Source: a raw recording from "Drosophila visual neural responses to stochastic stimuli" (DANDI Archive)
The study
The authors image the motion-detection circuit in the optic lobe of living Drosophila by two-photon microscopy while flies view visual stimuli. T4 (light edges) and T5 (dark edges) cells are direction-selective. The authors alter ion channel expression in single cell types to ask how input timing sets speed tuning.

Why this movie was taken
It is one of many recordings comparing manipulated and control flies. By its label (T4T5_GC6f_Mi1) this female is a genetic control: Mi1 driver, no manipulation. T4 and T5 carry GCaMP6f, brighter as calcium rises (excitation 930 nm). Left: fluorescence, fixed contrast. Right: dF/F against each pixel's 25th percentile in the clip, from -100% (black) to +420.7% (white). Clip 0-59.69 s, 195 frames about 0.31 s apart, each averaging 4 raw frames (first 780 of 12762; times assume 13 Hz, though the series header says 3 Hz). Stimulus content and timing within the clip are not stored; scale unknown; orientation may be rotated or mirrored. Stored frames appear motion-corrected; 179 raw frames were moved back, leaving black margins and possible jumps. Bleaching is uncorrected; horizontal stripes or uniform flicker are probably stray stimulus light. The clip was not chosen for its content and may be uneventful.

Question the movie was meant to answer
Does T4/T5 fluorescence change during the visual session in this control fly, and if so where, when and how strongly?

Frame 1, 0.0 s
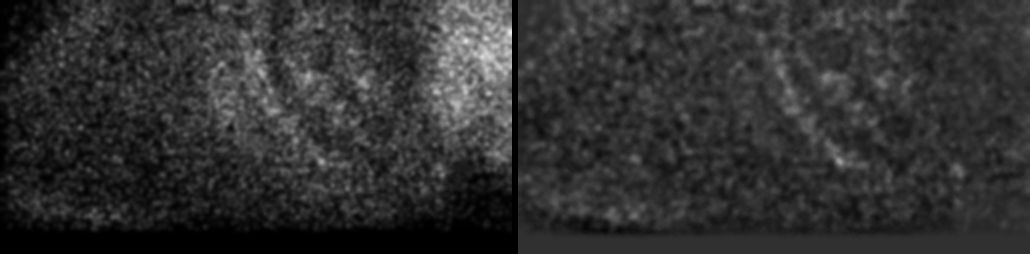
T4 and T5 are the first strongly direction-selective neurons in the fly's motion pathway. From other work, T4 dendrites in medulla layer 10 compare neighbouring columns, combining fast cholinergic excitation from Mi1 and Tm3 with inhibition from Mi9, Mi4 and CT1; T5 does the equivalent for dark edges in the lobula. Their axons sort into four lobula plate layers by preferred direction. Calcium entering during depolarisation brightens GCaMP6f, slowly enough that each signal outlasts the voltage response. The study alters channels in single cell types such as Mi1 to shift input timing; here Mi1 is unmanipulated, so this fly shows normal responses.

At the start, the labelled neurites form a thin curved band bordering patchier neuropil, probably a T4/T5 arbor layer, though which one cannot be told from this plane. Parts of the band sit modestly above their own low baseline in dF/F, most clearly at one spot along its lower end, which suggests some terminals or dendrites already hold raised calcium. Noise, tissue movement or later bleaching could contribute. The brightest tissue, at the edge of the field, is near baseline in dF/F, so its brightness probably reflects dense label or autofluorescence, not activity.

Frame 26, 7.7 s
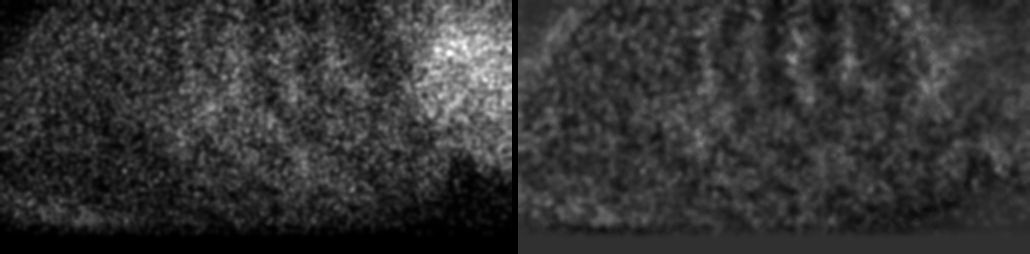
The T4/T5 arbors show no calcium response here that can be separated from brain movement. The single thin band had faded by 1.2 s, and by 2.5 to 3.7 s the labelled neurites formed several nested, curved bands separated by dimmer gaps. From 5.2 s the dF/F signal ran instead as straighter, nearly parallel stripes with dark gaps, still present at 7.7 s. GCaMP6f could decay within 1.2 s, but calcium alone would not rearrange the bands. The borders of the bright tissue and the lower tissue margin also change in dF/F, so the brain probably shifted, partly through the focal plane where correction cannot follow.

The nested bands could be lobula plate layers, where T4/T5 terminals sort by preferred direction, though that is a guess. The first note's hint of raised calcium in the thin band is now weaker, because displaced tissue could explain it. Local activity within the stripes remains possible, as the stimulus timing is unknown.

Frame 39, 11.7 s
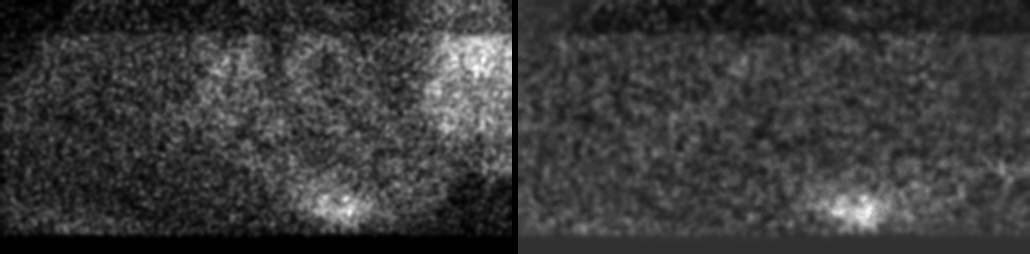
T4/T5 neurites have probably given a first strong calcium response at the upper end of the arbor, and another is now starting at the lower end. From 8.6 s the second and fourth of four nested bands, counting inward from the band farthest from the dense tissue, brightened at their upper ends, and parts exceeded the dF/F scale from 8.9 to 9.8 s. The tissue had shifted sideways, but these foci became two to four times brighter than the same tissue at rest, and those in the fourth band outshone the dense tissue, while the bands beside them changed less. Refocusing alone is therefore a poor explanation. The second band faded by about 10 s and the fourth by about 11 s, and no activity travelled along either. Four bands match the four lobula plate layers into which T4/T5 axons sort by preferred direction (PMC5582866), which is the likeliest identity.

At 11.7 s a compact patch at the lower end of the outermost band shines several-fold above its baseline, after only a faint hint at 11.4 s. The array is known to be retinotopic, so a stimulus crossing a small part of visual space could drive neighbouring terminals together. Light outside the brain has been rising since about 8 s, probably from a brightening stimulus screen, so a bright edge may be passing. The brain also moved at 11.7 s, so refocusing could contribute to this patch.

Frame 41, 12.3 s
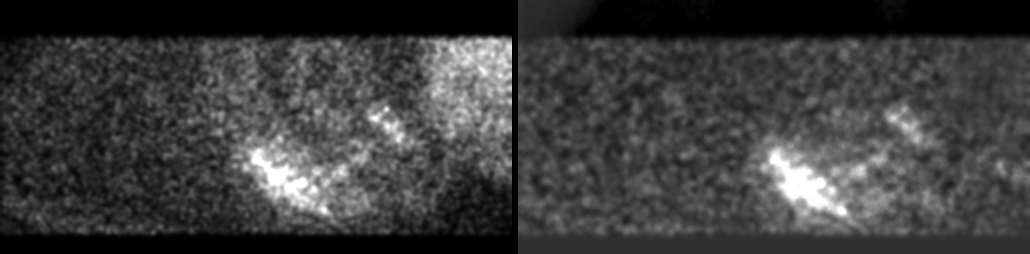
T4/T5 neurites are probably in a strong, local calcium response, passing from one group of neurites to the next. The patch from 11.7 s has largely faded, while the adjoining neurites of the outermost band brighten into an oblique strip. Its core saturates the dF/F scale, so fluorescence there is more than five times its baseline and the true peak is hidden. By 12.3 s a second, short, roughly parallel segment has lit up nearer the dense tissue, in the innermost band, with fainter neurites between them.

In a retinotopic array, an edge sweeping across visual space would recruit neighbouring columns in turn like this, while GCaMP6f in those driven first decays within a few tenths of a second. The two segments probably belong to different arbor layers serving the same columns. The dense tissue stays nearly in place and near baseline as they brighten, which strengthens the calcium reading from 11.7 s. Light outside the brain is still rising, which fits a bright edge and so a T4 response, although the stimulus itself is not recorded. Focal drift could still have reshaped the strip.

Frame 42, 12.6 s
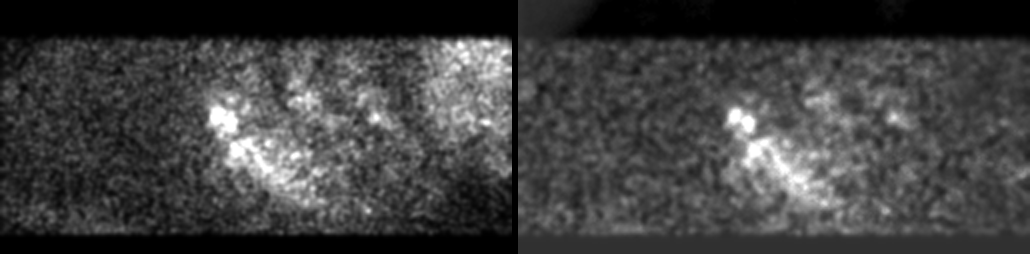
The calcium response in the T4/T5 neurites is advancing along the arbor, most likely as successive columns are driven in turn. The stretch that saturated the scale at 12.3 s has dropped to a thinner, dimmer band, while two compact spots just beyond its upper end, near baseline one frame ago, now exceed the scale. Since the first patch at 11.7 s, the peak has moved away from the lower end of the bands. The partial fading over 0.3 s fits GCaMP6f decay in neurites whose drive has passed, and the spots may be terminals or dendrites of a few neighbouring columns.

The short segment nearer the dense tissue has also shrunk to a small focus, and a faint patch has appeared between it and the main band, perhaps activity in another layer. The fading band keeps its line and the dense tissue its place, so simple sideways drift is a poor explanation. A focal shift is less easily excluded, and the stimulus remains unknown.

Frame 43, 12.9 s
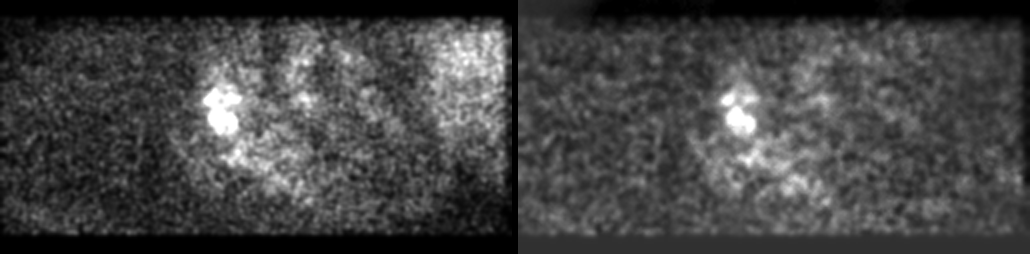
The calcium response in the T4/T5 neurites has now moved about halfway along the visible outermost band, where the neurites reached last are strongly active while those driven earlier recover. The lower stretch has broken into dim patches that are still slightly above baseline. The foci that appeared beyond its upper end at 12.6 s still exceed the dF/F scale over a larger area, and further bright spots have joined them just above, continuing the direction of travel since 11.7 s. The small focus nearer the dense tissue has faded too, while the patch between it and the main band persists weakly.

This order fits a stimulus driving neighbouring columns in turn, with GCaMP6f lagging behind the voltage. The compact foci may be clustered terminals or dendrites of a few columns. The margins show that the motion correction jumped, so exact distances are unreliable and a focal shift may contribute. However, the dense tissue stays near baseline, and a correction error alone would not brighten one end while dimming the other.

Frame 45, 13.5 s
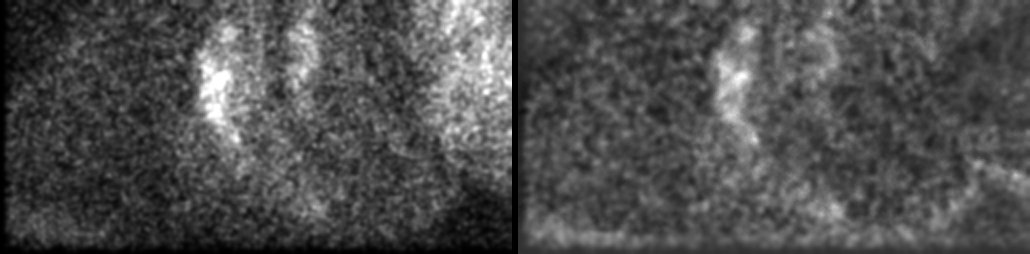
The T4/T5 calcium wave is still advancing toward the upper end of the arbor, although its intensity is falling. By 13.2 s the compact foci had joined into a continuous strip along the outermost band, reaching well past their former upper edge. By 13.5 s only traces of the strip still touch the top of the dF/F scale, while the neurites driven earlier lower down have mostly faded. Neighbouring columns were probably recruited as the first foci declined, with GCaMP6f reporting falling calcium in those already passed.

A parallel strip nearer the dense tissue, in the third band, is active too. Its peak has climbed from mid-band at 12.6 s to near the top of the field at 13.5 s, keeping pace with the outermost band, with dF/F between about 140% and 200%. Activity travelling in step in two bands is better explained by one stimulus crossing the same columns in two layers than by resting label. The dense tissue's lower border stands out in dF/F, showing that the brain has shifted again, so the decay rate is uncertain.

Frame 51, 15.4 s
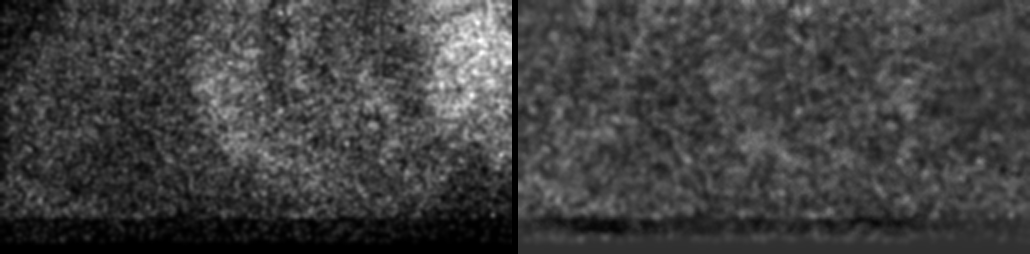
The T4/T5 neurites complete their response at the upper end of the arbor and return to rest. At 13.8 s a compact focus at the top of the outermost band, only modestly bright before, exceeded the dF/F scale while the rest of the strip dropped sharply. It faded from 14.2 s, while the upper end of the parallel strip, which had touched the top of the scale at 13.8 to 14.2 s, stayed raised at 14.5 s and, as a small spot, at 14.8 s. The wave therefore crossed the visible arbor in about two seconds in the outermost band, with the parallel band trailing slightly, and activity may have continued beyond the field.

By 15.4 s the neurites show only a dim, diffuse curved band near baseline, probably resting GCaMP6f. Decay within about a second of the last strong drive suits this indicator. Small patches lower down at 14.8 to 15.1 s were weak and coincided with brain shifts, which may also have blurred the band, so they are not a convincing second response.

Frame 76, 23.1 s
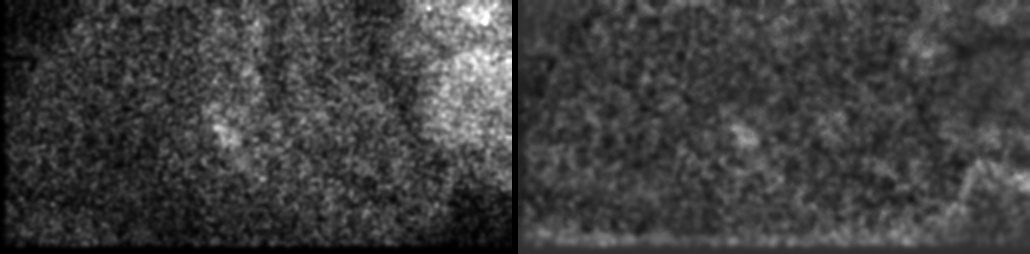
The T4/T5 neurites respond again, in a smaller but much longer event that stays in one place. From 15.7 s a patch in the middle of the outermost band brightened, holding a mean dF/F above 100% from 16.3 to 18.5 s, with individual spots approaching the top of the scale near 18.2 s. It was still raised, by about 70 to 85%, from 19 to 21 s and sank to about 40% by 22 s. Weaker spots at the matching position in the third and fourth bands rose over the same period, so the same columns were probably active in several layers, and activity did not travel along the band.

This decline takes several seconds, whereas the travelling wave faded within about one, so indicator decay alone does not explain it. Calcium may have been sustained by continued or repeated drive, or a well-labelled structure may have stayed in the focal plane. The dense tissue keeps its brightness as the patch rises, which argues against a general focal change. At 23.1 s a compact spot in the same place is only modestly raised, and because the dense tissue's outline has changed, movement is an equal explanation there.

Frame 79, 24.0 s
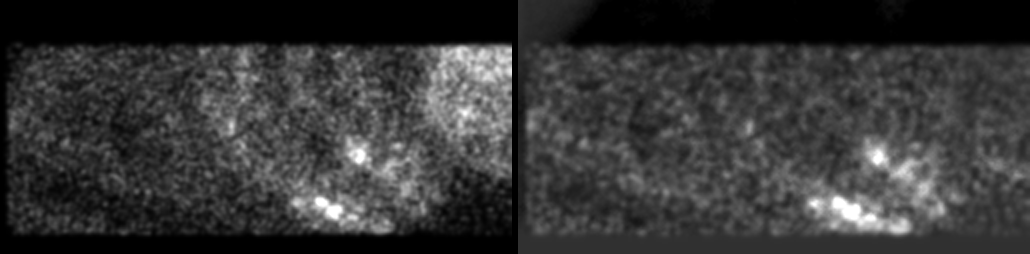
The T4/T5 neurites are entering a strong new calcium response, comparable with the 12 to 14 s wave. At 23.4 s small patches brightened by the dense tissue's lower border. By 23.7 s activity had extended along the lower arbor, away from the dense tissue, and by 24.0 s a chain of foci in the outermost band exceeds the dF/F scale. A second, separate focus lies in the third band, nearer the dense tissue, with weaker neurites beside it.

The layout resembles the early wave about 12 s before, so a stimulus may be moving over the same columns again, in probably two arbor layers. Light outside the brain, which rose during the first wave, is now falling, so this is probably a dark edge following the earlier bright one, and T5 would carry the response where T4 did before. The modest spot at 23.1 s had weakened by 23.4 s and was not where this response began.

The brain shifted again, as it did at 11.7 s. Refocusing may contribute, but the second focus lies well inside the field and the dense tissue does not brighten with it, favouring real calcium entry.

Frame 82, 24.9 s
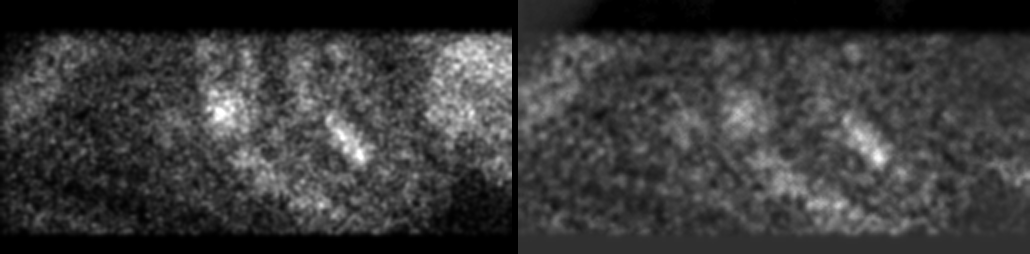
The T4/T5 neurites are again carrying a wave of calcium along the outermost band, in the same direction as the 12 to 14 s event, which strengthens the idea that a stimulus is driving neighbouring columns in turn. The lower foci that saturated the scale at 24.0 s dimmed by 24.3 s as the band lengthened upward. By 24.6 s its strongest signal lay at the new upper end, and by 24.9 s that stretch had faded too. A focus further along then shone strongly in fluorescence, with dF/F up to about 290%, so it is the advancing front of the wave and not merely resting label.

The third band behaves differently: its single focus grew into a saturated bar by 24.3 s, then declined almost in place, still active at 24.9 s. Its neurites probably belong to another layer with longer-lasting drive or different direction tuning, though that is a guess.

A diffuse patch emerging at the opposite edge from the dense tissue probably reflects brain movement, which may also alter the focus.

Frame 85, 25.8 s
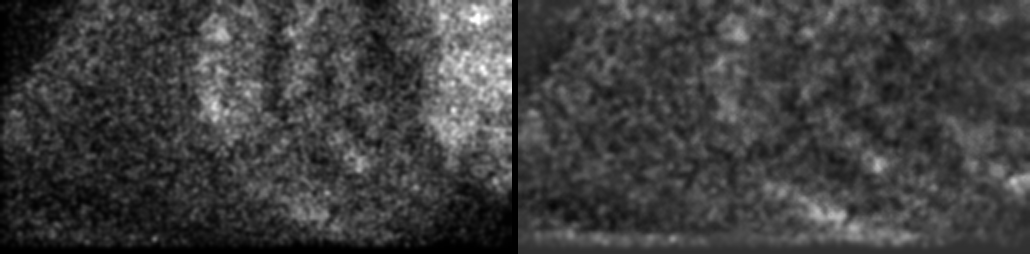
The T4/T5 neurites are recovering from the second wave, with the last activity at the far end of the outermost band. The focus leading the wave at 24.9 s strengthened slightly by 25.2 s, to a peak dF/F near 330%, as the neurites below it faded. By 25.5 s it had weakened into a taller, diffuse strip, and by 25.8 s only a small spot further along stayed raised, as if the last columns were driven weakly. The crossing again took about two seconds, as in the first wave.

The active bar in the third band fell sharply by 25.2 s and had shrunk to a small spot at its lower end by 25.8 s. Falling this fast, within a few tenths of a second, fits GCaMP6f decay once drive ends, so the longer drive suggested earlier probably stopped near 24.9 s.

At 25.8 s the lowest part of the main band brightens again in dF/F, but so do the lower tissue margin and the dense tissue's border, so movement is the likelier cause than a new response.

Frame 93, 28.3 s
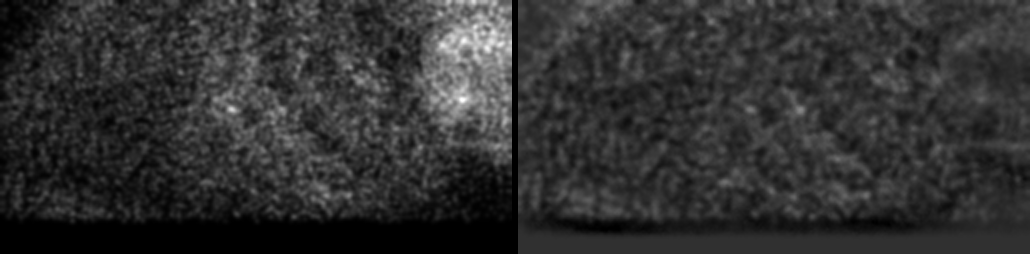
The T4/T5 neurites have returned to rest after the second wave, and none of them shows a convincing new response. The last spot in the parallel segment was weaker by 26.2 s and almost gone by 26.8 s, completing the GCaMP6f decay. The nested bands remain visible in fluorescence until 28.0 s while their dF/F stays near baseline, so they report resting indicator in the arbor layers.

The lowest neurites stay slightly and unevenly raised from 26.2 to 27.4 s, then fade by 28.0 s. The tissue margin and the dense tissue's border vary over the same period, which supports the earlier reading of movement, although weak lingering activity is possible.

By 28.3 s the brain has shifted again, as the wider lower margin and the dense tissue's changed outline show. Faint oblique streaks in the arbor barely exceed noise and coincide with that shift, so they are not yet evidence of renewed calcium entry.

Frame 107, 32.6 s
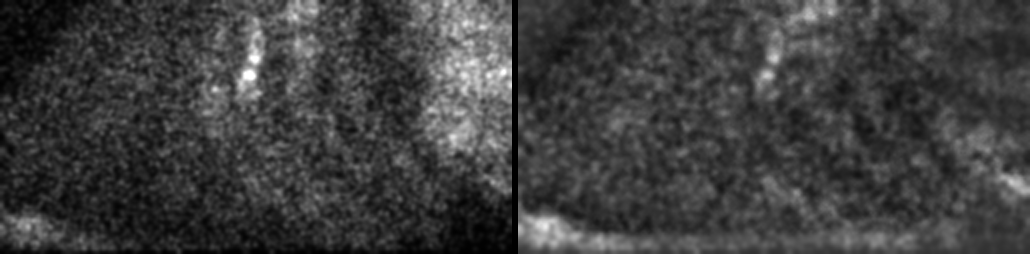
The T4/T5 neurites stay at rest for more than three seconds, then probably begin a new calcium response at the upper end of the arbor. From 28.9 to 32.0 s the nested bands keep their resting GCaMP6f but show no lasting rise in dF/F, and the faint streaks of 28.3 s do not develop, so they were not the start of a response. At 32.3 s signal appears at the top edge of the field, and by 32.6 s a short chain of foci has lit up, clearly above baseline though below saturation, with a weaker patch at the top of the neighbouring band.

The two large waves ran along the outermost band, from its lower part to its upper part. This chain lies in the next band inward, the second, and begins at the opposite end while the lower neurites stay quiet. A different layer is therefore responding, as expected if the stimulus now moves another way.

The brain has also moved since 31.1 s: the lower tissue margin and the dense tissue's border brighten in dF/F by 32.0 s, before the foci appear, and light outside the brain is starting to rise again. Refocusing may therefore contribute, though it would less readily explain such a compact chain.

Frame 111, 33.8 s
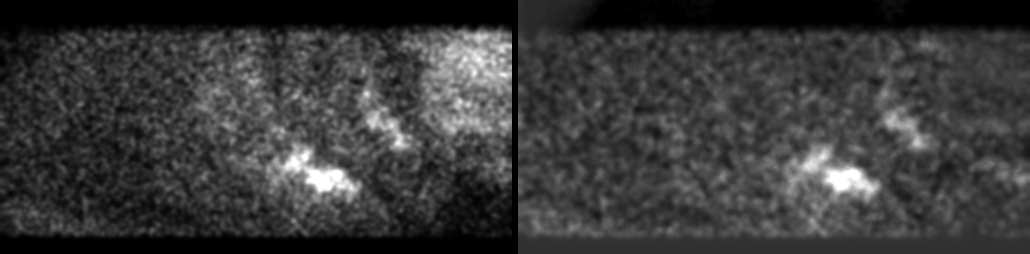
The T4/T5 neurites are carrying a third calcium wave, this time from the upper arbor toward the lower part, opposite to the two earlier large waves and in a different band. The upper chain peaked as compact foci at 32.9 s, touching the top of the dF/F scale, then weakened at 33.2 s as dimmer signal spread down the band. By 33.5 s a new cluster led the wave with a fading trail behind it, as expected if GCaMP6f decays in columns already passed, and by 33.8 s foci further along saturate the scale. A parallel segment in the fourth band, only faintly patchy at 33.5 s, is now clearly active too.

After allowing for brain movement, the first two waves followed the outermost resting band and this one follows the second. Adjacent bands with opposite preferred travel suit neighbouring lobula plate layers, where paired layers are known to prefer opposite directions (PMC5582866), although no marker confirms which layers these are. Light outside the brain is rising again, as in the first wave, so a bright edge moving the other way is a likely stimulus. The brain shifts as the wave descends, so refocusing may alter its brightness, but a shift common to the whole field cannot explain activity moving along one band and not its neighbour.

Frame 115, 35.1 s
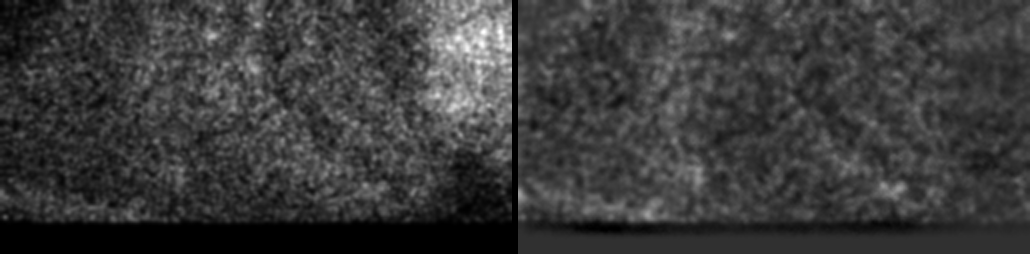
The T4/T5 neurites finish the third wave at the lower end of the arbor and return almost to rest. At 34.2 s the saturated cluster has spread into a chain of smaller foci reaching further down the band, while neurites behind it fade. By 34.5 s two foci remain, the sharper one at the far end, and by 34.8 s only weak patches and a small spot persist there. The parallel segment shifts its peak to its lower end at 34.2 s and is nearly dark by 34.5 s, as expected if both layers were driven by the same passing stimulus and GCaMP6f then decayed.

This wave crossed the arbor in roughly two seconds, much like the two opposite ones, so stimulus speeds may have been similar.

A weak, diffuse band further from the dense tissue rises in dF/F from 34.2 s. The brain is shifting, abruptly at 35.1 s, so displaced resting label is likelier than a new response, and the last faint patch is uncertain too.

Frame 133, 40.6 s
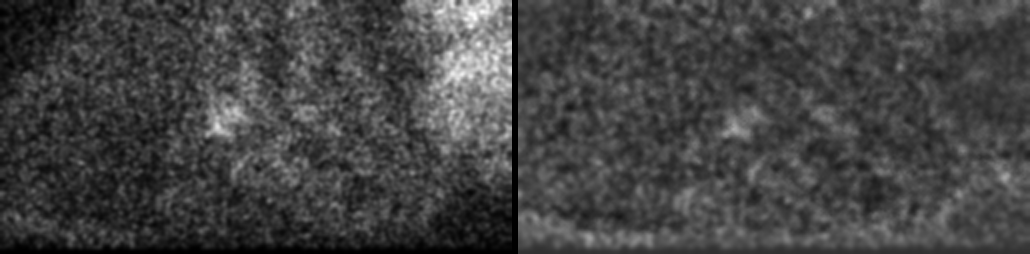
The T4/T5 neurites stay at rest for about five seconds after the third wave, then may begin a small local response. The faint patch left at the lower end of the arbor is gone by 36.0 s, and the diffuse band farther from the dense tissue fades into noise by 38.8 s without developing, which supports displaced label over activity there. The nested bands keep their resting GCaMP6f. Light outside the brain rose through about 34 to 36 s and then levelled off, so the third wave accompanied the third large change in light, after those near 11 and 23 s. That suits a stimulus change about every 12 s with varying direction and brightness.

At 40.6 s a compact focus in the middle of the outermost band rises modestly in dF/F, far below saturation, with a fainter patch in a neighbouring band. It occupies the same place as the long-lasting patch that followed the first wave, again during a bright period. A few columns may be weakly driven in several layers. However, the same place already held diffuse resting label from 36.9 to 39.7 s, and the dense tissue and lower margin shift at 40.6 s, so refocusing could have sharpened it.

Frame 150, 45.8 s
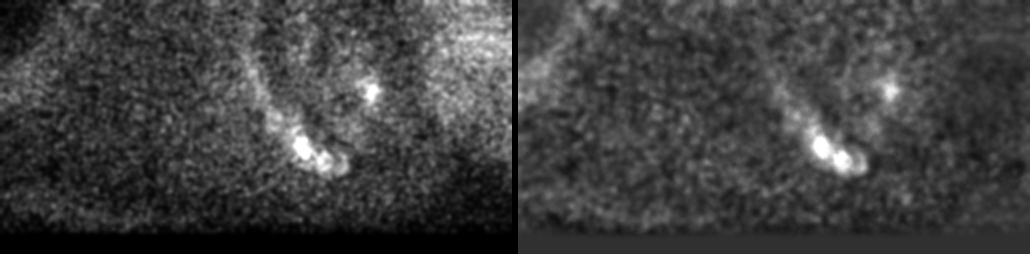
The T4/T5 neurites are carrying a fourth large calcium wave, again from the upper arbor toward the lower end along the second band. It enters at the top of the field at 44.3 s, touches the top of the dF/F scale there at 44.6 s, and reaches the middle of the band by 45.2 s. By 45.8 s the band's lowest foci exceed the scale with a fainter trail above them, probably GCaMP6f decaying in columns already passed. The upper end of the third band was active from 44.6 to 45.2 s and a focus in the fourth band at 45.8 s, so several layers respond as the stimulus passes. Band, order and pace match the wave about 12 s earlier. Light outside the brain is now falling, where it rose in the third wave, so a dark edge probably follows the same path and drives T5 in place of T4.

The mid-arbor focus of 40.6 s persisted in the outermost band, sharpened into a small ring at 43.1 s and nearly faded by 44.0 s without spreading. It may be weak local activity or refocused resting label, but it did not launch this wave. The brain shifts by 45.8 s, which could change the foci's intensity but poorly explains ordered descent along one band.

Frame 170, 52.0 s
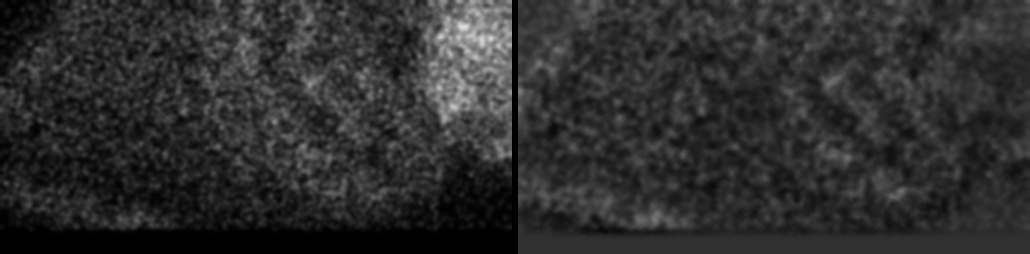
The T4/T5 neurites finish the fourth wave at the lower end of the arbor and then rest. The second band's peak reaches its lower end by 46.5 s, where it merges with activity in the lowest part of the fourth band into a broad arc that just touches the top of the dF/F scale. By 46.8 s that arc has weakened, and by 47.1 s only dim patches remain, as GCaMP6f decays. Weak spots linger longer than after the third wave, in the lower second and third bands until about 48 s and faintly to 49 s, and by 51.1 s the arbor is near baseline.

At 48.9 s several nested bands rise slightly along their whole length. No focus travels along them, and the dense tissue's outline has changed, so resting label coming into focus is likelier than a response. The weak streaks at 52.0 s barely exceed noise.

Light outside the brain fell across this wave and stays low from about 50 s. Four large waves have now each accompanied a change in light, spaced 11 to 12 s apart. The first two travelled up the outermost band and the last two down the second, as if bright and dark edges were shown in turn for one direction and then for the opposite one.

